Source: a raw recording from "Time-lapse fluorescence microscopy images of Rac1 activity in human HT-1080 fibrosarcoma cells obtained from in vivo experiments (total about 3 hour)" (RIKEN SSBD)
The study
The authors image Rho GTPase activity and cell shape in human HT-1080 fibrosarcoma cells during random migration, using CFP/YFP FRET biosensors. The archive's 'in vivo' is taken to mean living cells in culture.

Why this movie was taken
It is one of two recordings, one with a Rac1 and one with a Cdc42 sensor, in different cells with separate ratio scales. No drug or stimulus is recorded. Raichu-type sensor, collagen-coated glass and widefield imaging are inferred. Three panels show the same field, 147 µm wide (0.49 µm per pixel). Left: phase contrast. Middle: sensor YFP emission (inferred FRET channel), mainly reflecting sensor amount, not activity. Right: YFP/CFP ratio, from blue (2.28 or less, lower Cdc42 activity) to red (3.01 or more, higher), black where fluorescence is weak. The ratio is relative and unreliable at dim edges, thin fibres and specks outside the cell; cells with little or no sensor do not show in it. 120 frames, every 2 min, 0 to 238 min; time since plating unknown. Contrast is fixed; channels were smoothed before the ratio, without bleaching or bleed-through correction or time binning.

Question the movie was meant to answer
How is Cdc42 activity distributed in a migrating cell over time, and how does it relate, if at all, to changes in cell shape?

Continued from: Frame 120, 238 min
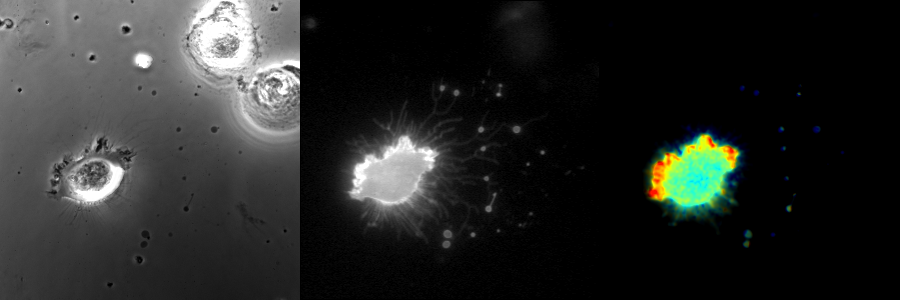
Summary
This HT-1080 cell migrates by repeatedly building and discarding fronts. Active Cdc42 gathers at spreading margins, where in other work it promotes actin assembly. Adhesions probably hold these margins while contraction, probably RhoA-driven, pulls in those that lose; neither was imaged.

At 0 min the cell was already polarised, with activity in its outer lamella, and it reversed by 10 min. It rarely kept a front for more than about 10–20 min. It turned its axis by 64 and 84 min, briefly held two free-side fronts at 112 min, and reversed by 134, 142, 154 and 164 min. At 154 min its active margin faced away from the neighbours, opposite a fan of tethers. Exchanges continued at the same pace from 170 to 230 min, and by 238 min activity had moved to an edge that had recently recoiled. Failed fronts often snapped in by 15–40 µm. The cell ended only roughly 35–40 µm from its start, so polarity was strong but not persistent.

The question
Distribution is clear: Cdc42 activity is highest in patches along protruding margins and usually lower over the body, and it relocates as the cell changes shape (0, 112, 154, 238 min). The average ratio of the margin exceeded that of the body in every frame. The whole cell's ratio dipped in mid-movie and recovered, so the decline was not simple bleaching; its cause is unknown.

Timing is only partly resolved. Along the edge, Cdc42 tracks movement over the 2 min just past (correlation about 0.66) better than the next 2 min (0.42). This fits other HT-1080 recordings, where protrusion and retraction precede Cdc42 activation and inactivation by 30–60 s (PMC4669460). Possible leads at 126, 140 and 196 min, all on recently retracted edges, are exceptions worth testing. In 44 of 47 large collapses the failing margin was less active than the rest of the edge just beforehand (8, 82, 118, 150, 206, 228 min), but most were already creeping back, so shutdown accompanies early retraction rather than clearly starting it. A few active or only partly dimmed ends also failed (94, 160 min), some dim edges advanced (68–72 min), and one dim corner recovered (152 min). This is correlation in one cell; thin or dim edges are less secure, and nothing perturbs Cdc42.

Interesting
1. Some retracted ground is re-used: new lobes arise among fresh tethers (38, 136, 156, 234 min). Ground left 8–16 min earlier was re-covered more often than ground never visited (48% against 28% per frame beside the edge), but ground left 2–6 min earlier was not favoured (27%). Simple back-and-forth movement could explain this; leftover adhesions as a short-term memory are a guess. Test: image paxillin with the sensor, or cut the tethers by laser and see whether re-spreading moves elsewhere.

2. Several protrusions narrow at the neck while their tips stay highly active, then dim (120, 132, 138, 166 min). Tension from rival fronts may defeat protrusion and then shut Cdc42 off; in neutrophils, membrane tension from one front inhibits others (PMC4900667). Moderately sure of the order, unsure of the cause. Test: combine a RhoA sensor or tension probe with local blebbistatin, or ablate the rival front.

3. Round, sensor-containing bodies swell on the retraction fibres within minutes, first in the fan present at 0 min, and several stay in place from about 40 to 238 min. One vanishes as a lobe of the same cell spreads over it at 154 min, perhaps taken back up. Migrasomes form in this way on fibre ends and branch points (PMC10397319), so that is the likeliest identity, but no marker confirms it. Test: tetraspanin-4 labelling, electron microscopy, and checking whether cells take them up.

